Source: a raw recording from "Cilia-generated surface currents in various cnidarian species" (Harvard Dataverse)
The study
The authors filmed live cnidarians of many groups (corals, anemones, corallimorpharians, zoanthids, octocorals, hydrozoans and others) after applying a concentrated suspension of fluorescent beads, to trace any water movement along the body surface. There are usually three specimens or colonies per species, with no recorded treatments or controls.

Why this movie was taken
It is one recording of this species survey: Aiptasiogeton sp., specimen #2, a sea anemone (solitary polyp, tentacles around an oral disc). Beads of 63-75 µm are the bright dots, clumps or clouds, and discs when out of focus. Cilia and tissue are not labelled; tints come from the red fluorescence lighting. Single-panel magnified colour-camera view; the round black border is the edge of the optics. Orientation and time of bead application are not recorded. Excerpt from 4.0 to 43.9 s of a 71 s video, overlapping the part the authors tracked; 300 frames, 0.1335 s apart (one in four kept), shrunk 1.5x, about 12 µm/pixel (inferred). Beads can also move by sinking, leftover flow or the animal's movements, and can stick in mucus; whole-view shifts and focus or brightness changes can come from the camera or operator.

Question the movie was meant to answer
Do beads move along the surface of this anemone, and if so, where, in which direction and how fast?

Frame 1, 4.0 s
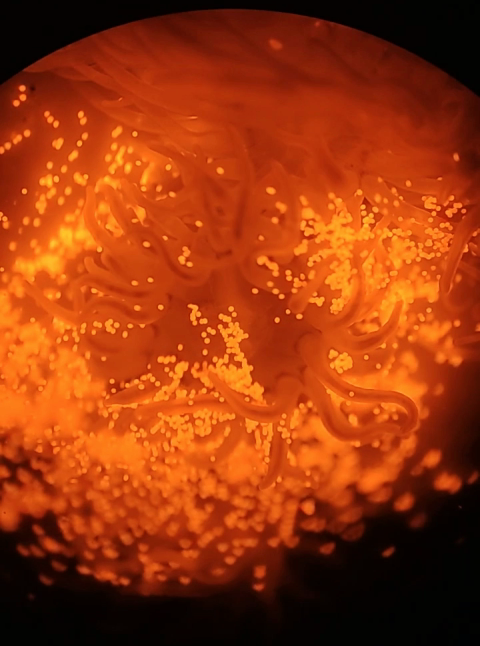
This is a living *Aiptasiogeton* polyp: a soft, water-filled column topped by an oral disc, with the mouth near its centre and slender, tapering tentacles around its margin. In sea anemones generally, muscle in the body wall bends and shortens the tentacles against the pressure of the gut fluid, while stinging cells and sticky spirocytes hold prey. Many anemones also have a ciliated epidermis that, with secreted mucus, moves particles over the disc and along the tentacles, either to the mouth as food or off the tips as waste. The beads test whether this species drives such transport, and in which direction; the cilia themselves are unlabelled and cannot be seen.

The polyp is expanded, with its tentacles spread and several curved or looped, so it has not withdrawn from the bead load. Beads lie on the otherwise rather bare oral disc as a loose patch stretching toward the tentacle bases, and they crowd between the tentacles on either side. Their clumping probably reflects mucus or simply dense application. Many more lie out of focus beyond the tentacles, perhaps settled on deeper surfaces or still suspended. One frame cannot separate ciliary transport from sinking or leftover flow; beads on the disc and tentacles will be the most telling.

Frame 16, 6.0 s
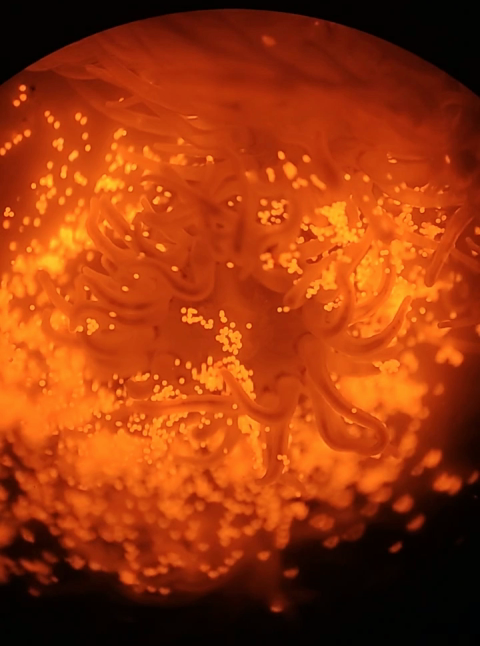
The polyp's tentacles are actively bending, while beads leave the gaps between them. The large looped tentacle steadily draws its bend inward, and several neighbours change curvature without general withdrawal. This is probably local contraction of tentacle muscle against the internal fluid.

A compact bead clump beside that tentacle slides smoothly outward from the disc and blurs as it goes, covering roughly 0.5 mm in 2 s (just under 0.3 mm/s). It moves opposite to the tentacle's bend, so the tentacle is not simply carrying it. Its cohesion suggests mucus binding. Some beads in the crowded area across the disc also shift outward and regroup, whereas scattered beads far from the polyp stay nearly fixed, which argues against a camera shift.

On the oral disc, the bead patch only rearranges into tighter groups, with no clear run to the mouth. Outward ciliary flow is plausible, but water displaced by tentacles, or sinking, could also produce the movement.

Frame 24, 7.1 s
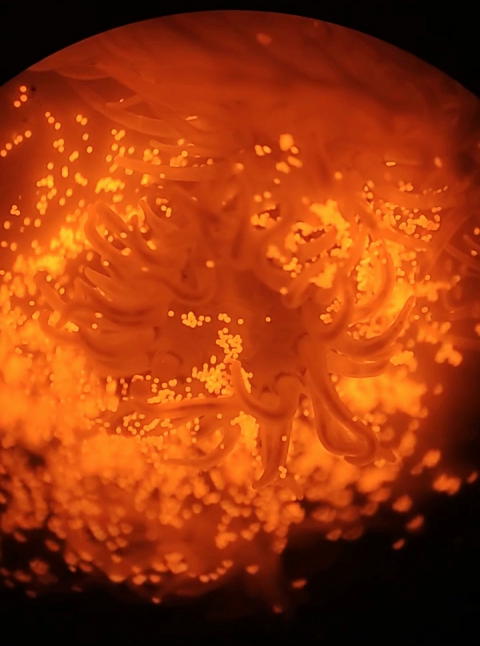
The polyp's outer crown is clearing beads outward while transport over the oral disc stays mixed. Beyond the tentacle bases, on the opposite side of the disc from the looped tentacle, a loose bead group moves steadily away from the disc, about 0.35 mm in 1.1 s (just over 0.3 mm/s). Distant scattered beads hardly move, so this is local flow. Its similarity in speed to the earlier clump strengthens the case for outward flow around the crown, perhaps cilia-driven, though tentacle-driven or leftover flow remains possible.

On the disc, a few separate beads drift across the surface at roughly 0.2 mm/s. One leaves a tentacle base heading inward, while another at the far end of the row heads outward. The main clumps barely shift, probably held by mucus or contact. This resembles a cross-disc current more than convergence on the mouth.

The looped tentacle keeps folding and narrowing, consistent with continued muscle contraction. Much of the blurring and sharpening elsewhere is a focus change, so it cannot show beads rising or sinking.

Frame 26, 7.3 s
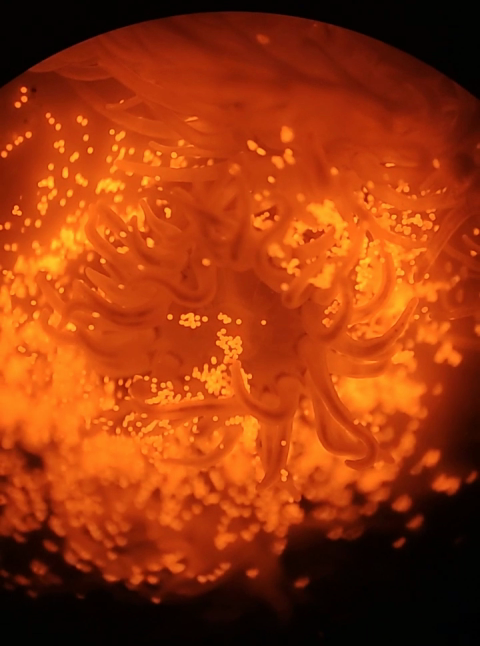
The polyp still carries particles outward past one side of its crown, with no new behaviour in this quarter-second. The loose bead group beyond the tentacle bases keeps moving away from the disc by about 0.1 mm (roughly 0.4-0.5 mm/s), on the same heading and a little faster than before. The whole view jerks by about 0.06 mm and swings back within this interval, so such short steps are only rough, but distant beads end almost where they began. The continued heading argues for a sustained local current rather than a single tentacle flick, but does not show that cilia drive it.

On the disc, the isolated bead slides toward the stationary clumps at about 0.25 mm/s, and one by the tentacle bases creeps slowly outward. The clumps do not follow, so flow seems to carry single beads past material that mucus or contact probably holds.

The looped tentacle narrows its fold and hooks its end more tightly, probably through further muscle contraction. The bead-filled area outside the crown briefly blurs and sharpens with the same disturbance, giving no evidence of transport there.

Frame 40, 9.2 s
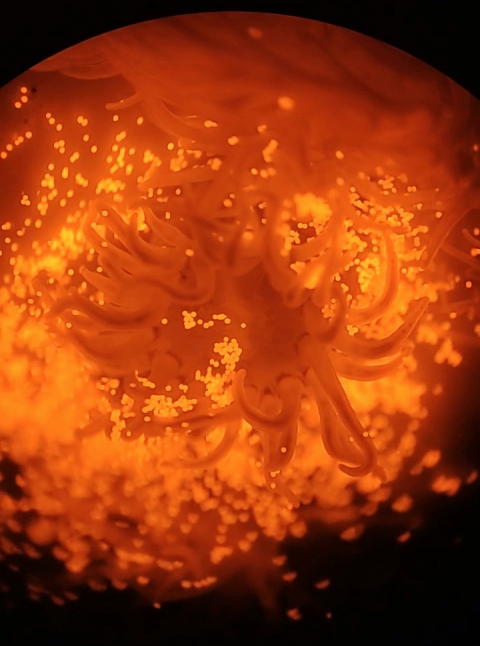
The polyp now seems to be sorting its bead load at two speeds: slow gathering on the disc, faster outward spread beyond the crown. On the disc, the isolated bead keeps crossing, now at just under 0.15 mm/s, and the small beads ahead of it shift the same way toward a clump that stays put. The patch leading to the tentacle bases tightens while creeping outward at about 0.05 mm/s, so those clumps are slowed rather than fully held, as the last note implied. Between the bases, loose beads draw into compact clusters and strings, probably through mucus binding, although tentacle crowding could also pack them.

Outside the crown, blurred beads at the edge of the cloud move away from the polyp at a few tenths of a millimetre per second, while distant beads stay fixed. Outward motion on several sides fits radial surface clearing, but also sinking or spreading. Nothing visibly converges on the mouth.

A short tentacle beside the patch curls into a tighter U, probably by local muscle contraction, and may be nudging nearby beads.

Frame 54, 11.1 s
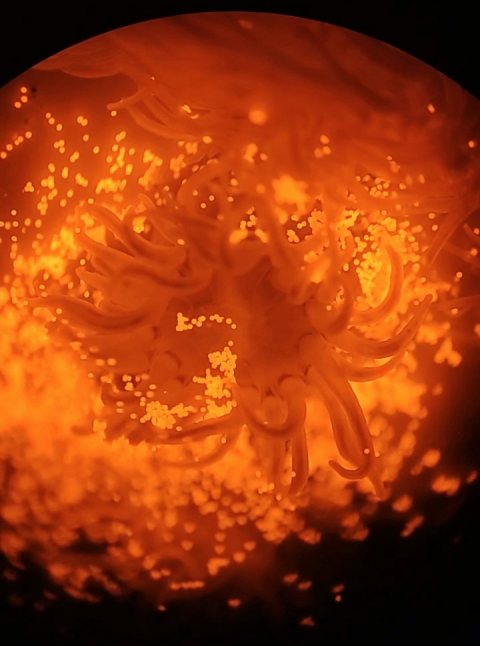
The polyp's oral disc is still shedding beads slowly outward, but now as linked groups. The isolated bead appears to have joined the row near the mid-disc. The outer end of the row then shifts about 0.1 mm away from the disc centre, toward the tentacles, while the rest of the row hardly moves and the larger clumps creep toward the tentacle bases, all at only 0.05-0.06 mm/s. The disc centre stays in place, so the bead groups probably slide over the epidermis, perhaps bound by mucus and moved by cilia, though slight flexing of the margin may contribute. None heads for the mouth.

Beyond the far side of the crown, several blurred clumps drift in roughly the same direction as the disc row, at 0.2-0.3 mm/s. There they travel along the crown rather than away from it, so the purely radial clearing suggested earlier now looks too simple: a broader current may be superimposed.

Several tentacles on the side the row is approaching reach farther outward, and the looped tentacle re-coils its tip. These movements could stir that water too.

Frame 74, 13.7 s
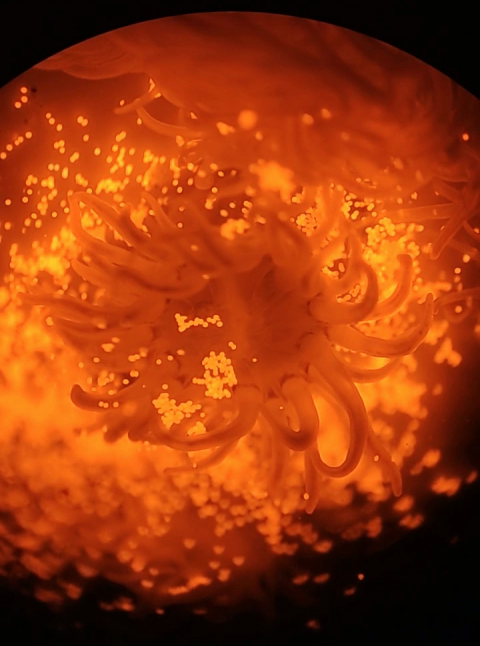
The oral disc is still passing beads toward the tentacle bases, but by shedding small pieces from stalled clumps. The row near mid-disc stays almost in place while what seem to be its end beads break away toward the larger clump at about 0.1 mm/s, so the row is more loosely linked than I suggested. The lower part of that clump detaches and slides about 0.35 mm (0.13 mm/s) to and along the margin, where it shrinks from view, probably partly hidden by a curving tentacle. The upper part moves much less. Uneven mucus adhesion over outward ciliary flow would explain this, but the neighbouring clump shifts slightly inward, so tentacle pushing probably contributes.

Several tentacles keep bending: the looped one opens into a broad arch, and a short one extends its tip beyond the crown. Blurred clumps past the far side keep drifting at about 0.15 mm/s while distant beads stay fixed, consistent with a persistent local current. No beads visibly gather at the mouth.

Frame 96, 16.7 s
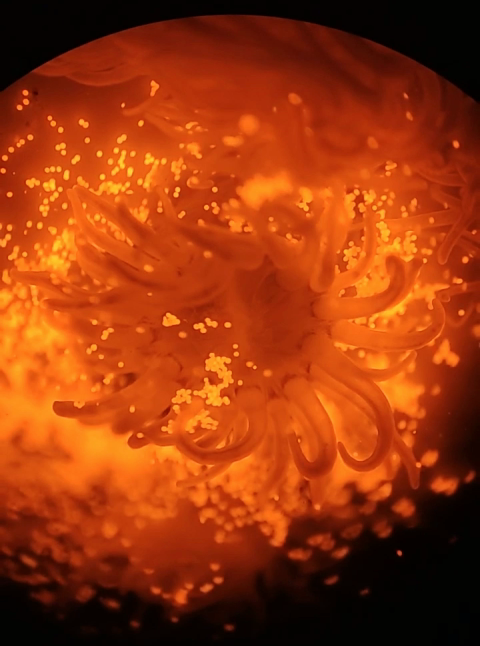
Tentacle movement now drives the clearest bead transport on the disc. The tentacle beside the bead clumps curls inward into a loop, probably by contracting muscle along one side, and the lower half of the neighbouring clump splits off and slides about 0.3 mm along the disc margin (0.1 mm/s), ending inside the curl. Its upper half swings toward the large clump, then backs away slightly. This favours the pushing I treated as secondary in the last note over uneven mucus adhesion on ciliary flow.

The mid-disc row pulls apart: its outer end shifts outward at only about 0.04 mm/s while the rest lags or edges the other way, so outward flow there is weak or patchy. Another tentacle extends with two beads still riding on it, suggesting adhesion.

Beyond the crown, a lone particle travels steadily at about 0.25 mm/s past nearly stationary clumps, probably in suspension, so residual currents remain a real alternative. No beads visibly reach the mouth.

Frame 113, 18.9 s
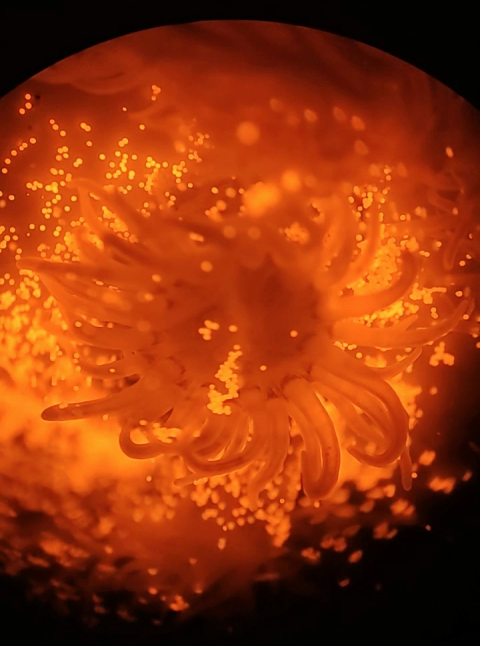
The polyp's crown is opening into a radiating fan, and beads leave its disc margin in two places. The lobe nearest the large clump separates and slides outward about 0.4 mm in 1.2 s (0.3 mm/s), then nearly stalls between the tentacles. Meanwhile, the short tentacle beside it folds its outstretched tip into a U, probably by contracting longitudinal muscle on one side. The tentacle may draw or hold the clump with sticky mucus or displaced water, but cilia could have delivered it. The clump caught earlier inside the neighbouring curl fades from view, probably dropping behind the tentacles. The remaining large clump straightens into a column and hardly travels, after allowing for a small whole-view shift.

Elsewhere on the disc, the compact clump at the outer end of the row leaves: it travels about 0.5 mm outward over the tentacle bases at just under 0.3 mm/s, blurring steadily, so it has probably lifted off the epidermis. A single bead goes the opposite way, from near the tentacle bases inward and across the disc at about 0.25 mm/s. Outward clearing is therefore not uniform, and this bead may ride in water above the epidermis. Ingestion is not visible.

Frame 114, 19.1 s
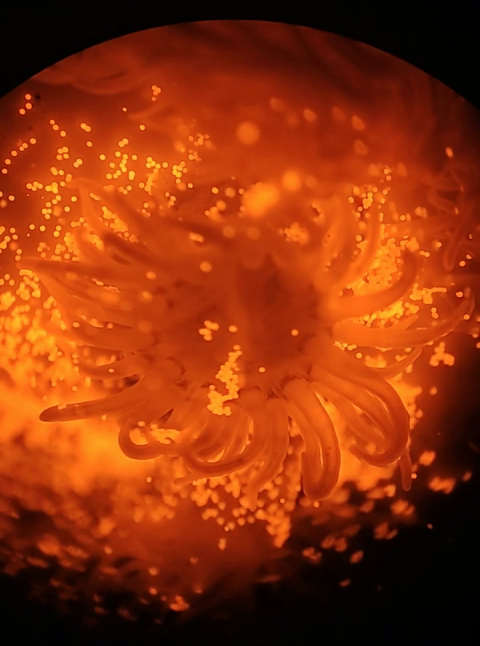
The polyp makes no measurable adjustment in this fraction of a second. The straight, outstretched tentacle beside the curled one holds its tip in place, and the beads on its upper edge stay where they were, so nothing is carried along its surface over this step. The slight apparent shift of the whole scene belongs to the camera.

The curled tentacle holds its U shape, and the clump beside it barely shifts, as does the large clump on the disc. The delivery seen in the last note has therefore stalled, with the clump probably held by mucus or trapped between the tentacles.

Two single beads on the disc move only about a hundredth of a millimetre, one toward the tentacle bases and one across the disc. These steps are at the measurement limit and do not indicate a shared direction of ciliary flow. Outside the crown, a lone particle continues to drift while nearby clumps stay nearly still, so residual water movement remains an alternative.

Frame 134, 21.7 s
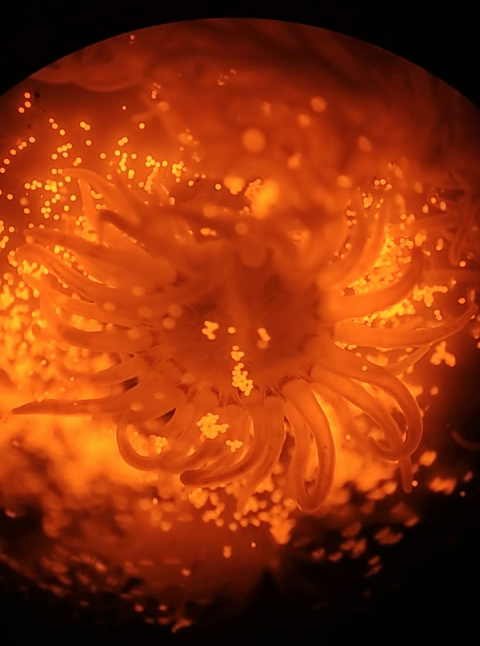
The polyp resumes outward clearing, carrying beads off the disc and over the tentacle bases. The large clump breaks in two: its outer lobe slides about 0.4 mm in 2.6 s (roughly 0.15 mm/s) onto the tentacle bases and sheds a small piece farther out, while the inner lobe swings aside, advances little and leaves a few beads behind near mid-disc. The disc and the adjacent tentacle bases do not move enough to explain this, so outward ciliary flow along the surface, with mucus binding the pieces, becomes more plausible, though sliding down a slope remains possible.

The delivery I called stalled was only pausing: the clump inside the curled tentacle stretches and splits into two pieces, which begin to shrink and soften, probably as they sink between or behind the tentacles. The straight tentacle beside it lengthens by about 0.3 mm and thins, as expected if longitudinal muscle relaxes while internal fluid extends it.

Clearing is still not uniform. A small bead group emerges from beside the inner lobe and drifts inward at roughly 0.2 mm/s, soft at first and then sharper, so it is perhaps settling from water above the epidermis. No ingestion is visible.

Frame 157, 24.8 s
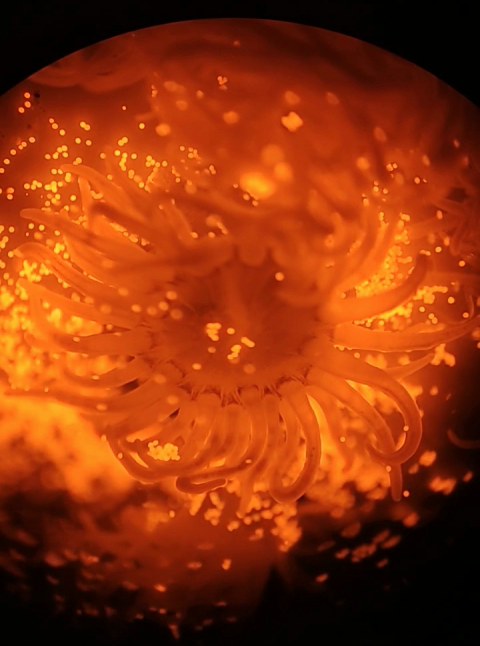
The polyp clears most of the remaining bead load from this side of its disc, and the stalled inner lobe finally leaves. It slides about 0.5 mm outward over the margin in 2 s (0.25 mm/s), narrows and vanishes among the tentacle bases, probably dropping between them, while a few beads stay behind near mid-disc. The outer clump travels about 0.7 mm (0.2 mm/s), largely intact, first outward along the tentacles and then sideways across them. It slows inside the curled tentacles.

Sequential departure along a similar route supports sustained outward surface transport, with mucus holding the clumps together. The late sideways turn fits tentacle movement better, because the neighbouring tentacles are bending and one doubles back its tip. Sinking down the crown remains possible.

Free beads do not share this route. Soft-edged ones now drift inward over the tentacles beside the curled group at 0.1-0.3 mm/s. A single bead crosses from near the disc centre toward the opposite margin at about 0.35 mm/s, and the bead pair it leaves edges back toward the beads at mid-disc at about 0.1 mm/s. No ingestion is visible.

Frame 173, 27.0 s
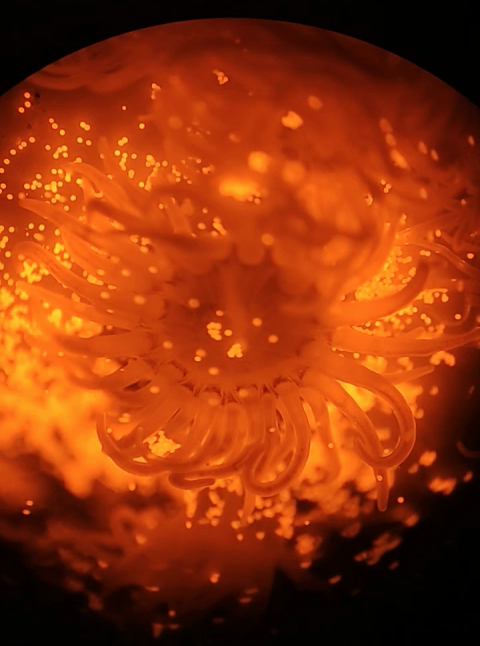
The polyp holds its cleared bead clump in the crown while free beads stream in over the tentacles and across the disc. The clump inside the curled tentacles barely travels, despite small rearrangements. The outer tentacle wraps around it and lifts its tip, probably by one-sided muscle contraction. Enclosure plus mucus may hold the clump, with no sign that it is being carried to the mouth. A neighbouring tentacle also tightens its loop.

Near the disc centre, the drifting bead pair meets the few beads left behind there and stops with them, forming a second compact clump, probably by sinking onto the surface and sticking. Soft-edged beads pass it without stopping: one moves from near the tentacle bases across toward the opposite side, roughly 0.45 mm in 2.2 s (0.2 mm/s), and others follow similar lines. Several soft beads arriving over the crown slow near the disc margin and begin to turn back outward, becoming sharper as they turn. This suggests an inward current above and outward flow nearer the surface.

Outside the crown, a bead pair enters and drifts at about 0.35 mm/s past the polyp rather than away from it, so ambient flow still confounds any ciliary reading. No ingestion is visible, though the mouth itself cannot be made out.

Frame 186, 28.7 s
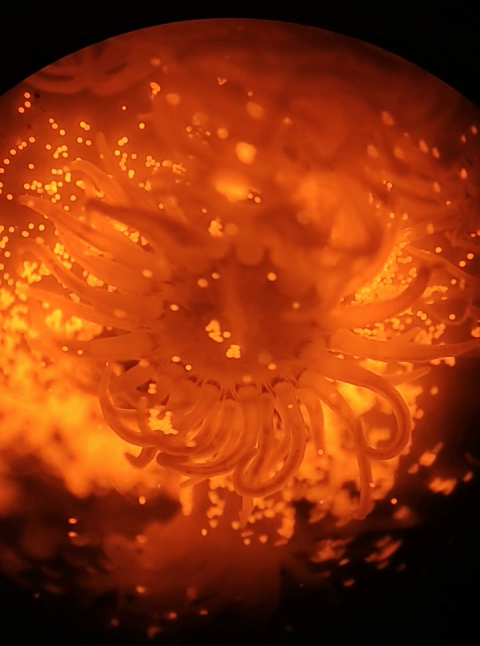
The polyp's disc now appears to carry beads in two opposing layers. Near the bead-holding tentacles, a sharply focused single bead creeps outward at about 0.1 mm/s, while a soft-edged one passes it going inward from the tentacle bases onto the disc at nearly 0.3 mm/s. Another bead crosses from mid-disc toward the opposite margin at a similar pace, while the two mid-disc clumps stay put. Some beads make the change themselves: they arrive soft over the tentacles, turn near the disc margin and leave outward in sharper focus. This suggests outward transport along the epidermis, possibly ciliary, beneath an inward current, though bead depth is not measured directly.

The curled tentacles also draw inward, probably by muscle contraction, and the enclosed clump moves about 0.3 mm toward the disc with them; the nearly stationary distant beads argue against a camera shift. A bead pair beside them moves inward at about 0.3 mm/s, close to a rising tentacle tip. It could be stuck there, but matches the soft bead's course, so current may carry it. None visibly reaches the mouth.

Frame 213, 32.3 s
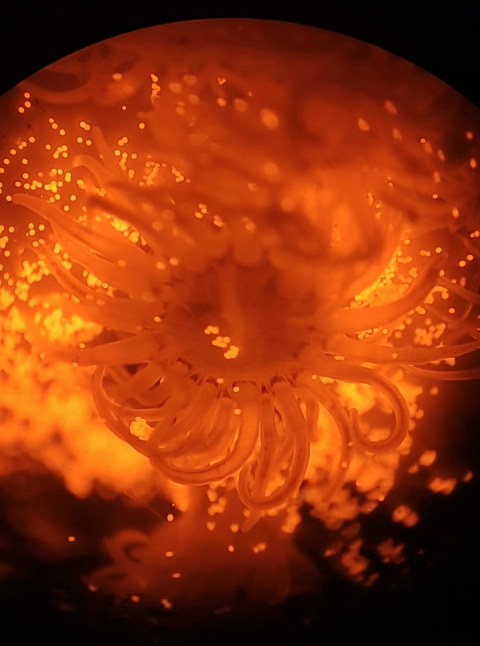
The polyp again shows opposing transport, now meeting at the disc margin beside the curled tentacles. A fairly sharp bead leaves the edge of the central clump and slides steadily outward about 0.35 mm to the tentacle bases (0.2 mm/s), while two soft-edged beads travel inward over the tentacles at 0.2-0.3 mm/s. One reaches the margin, sharpens and nearly stops. On the same side, several other beads complete a U-turn: they come in soft, sharpen within the margin and go out again at 0.2-0.3 mm/s, and the bead pair seen earlier also reverses outward. The simplest reading is that beads sink from an inward current into an outward surface layer, possibly ciliary. The mid-disc clumps hardly advance, consistent with mucus or contact holding them, although one piece separates from the row.

The bead-holding tentacles swing outward again, probably through changing longitudinal-muscle contraction, and their enclosed clump shifts with them by about 0.25 mm and becomes partly hidden. This reverses the earlier inward move, so the tentacles seem to hold the clump rather than feed it to the mouth.

Beneath the crown, one bead drifts at about 0.1 mm/s while others pass at 0.3-0.35 mm/s, so background flow persists. A second, blurred set of tentacles is spreading there, probably a neighbouring polyp's, and could stir this water. No ingestion is visible.

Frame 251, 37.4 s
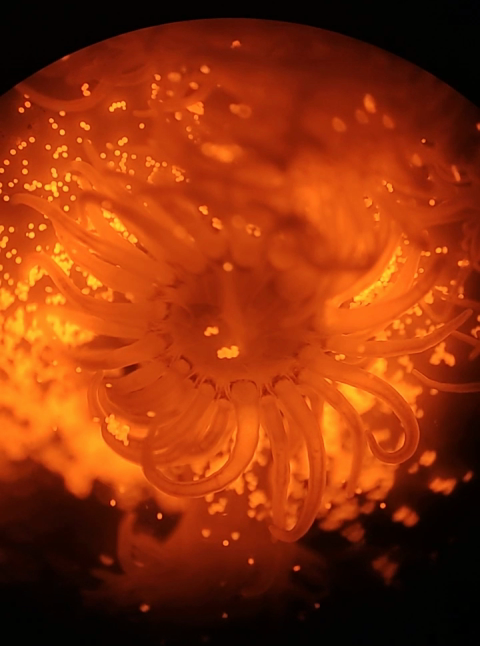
The polyp's surface layer keeps taking free beads outward at the disc margin, while its mid-disc clumps merge rather than leave. The middle piece of the bead row shifts about 0.1 mm to join the larger clump near the disc centre, and both then stay put, probably through mucus binding and contact. The beads at the near disc margin leave outward over the tentacles, so the stalled bead in the last note was only pausing. Ciliary transport would fit, though water displaced by tentacles could contribute.

A soft-edged bead crosses from one side's tentacle bases past the disc centre to the far margin, about 1.3 mm in 5 s (0.25-0.3 mm/s). It passes a few tenths of a millimetre from the centre, where the mouth should lie, without stopping, which favours suspension over feeding.

A looped tentacle unrolls and reaches about 0.5 mm farther, consistent with muscle relaxation against internal fluid. The enclosed clump shifts another 0.25 mm outward, away from the mouth. Beneath the crown, single beads drift at 0.2-0.35 mm/s past stationary clumps and past the blurred second set of tentacles, so background flow persists.

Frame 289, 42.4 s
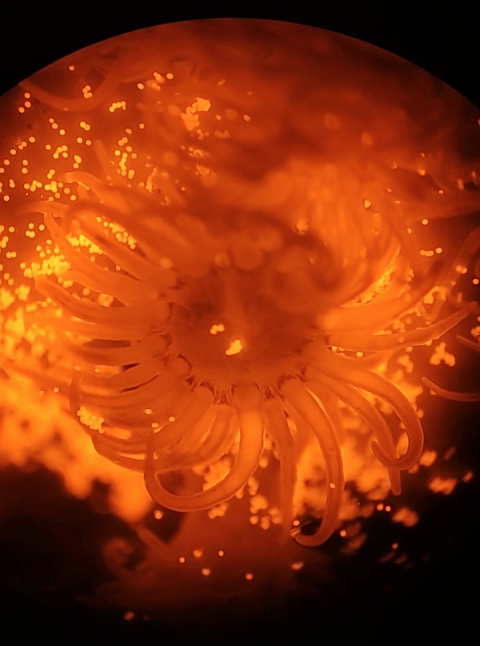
The polyp holds its last disc clumps close to the disc centre, while its crown reaches wider and outside water keeps circulating. Both mid-disc clumps shift by under 0.1 mm sideways and slightly inward, and the larger one pivots at the end of the pale stripe that runs to the centre, close to where the mouth should be. The disc surface moves the same way by about a third as much, so flexing explains part of this and mucus attachment probably keeps the clumps in place; a slow approach to the mouth cannot be excluded, because the mouth is not resolved.

The looped tentacle broadens and its hooked neighbour swings about 0.3 mm outward, as their muscles relax or contract unevenly. The enclosed clump travels about 0.35 mm farther from the mouth among its shifting tentacles. Over the nearby tentacles, a free bead creeps toward the disc at 0.1 mm/s.

Beneath the crown, several beads follow smooth arcs past the polyp at about 0.2 mm/s, past slower beads and fixed clumps. Another blurred crown, probably a neighbour's, is curling its tentacles in the same water. The arcs point to a curved background current, residual or stirred by tentacles, rather than radial surface clearing. On the far side, a blurred clump appears to move outward at about 0.15 mm/s. No ingestion is visible.

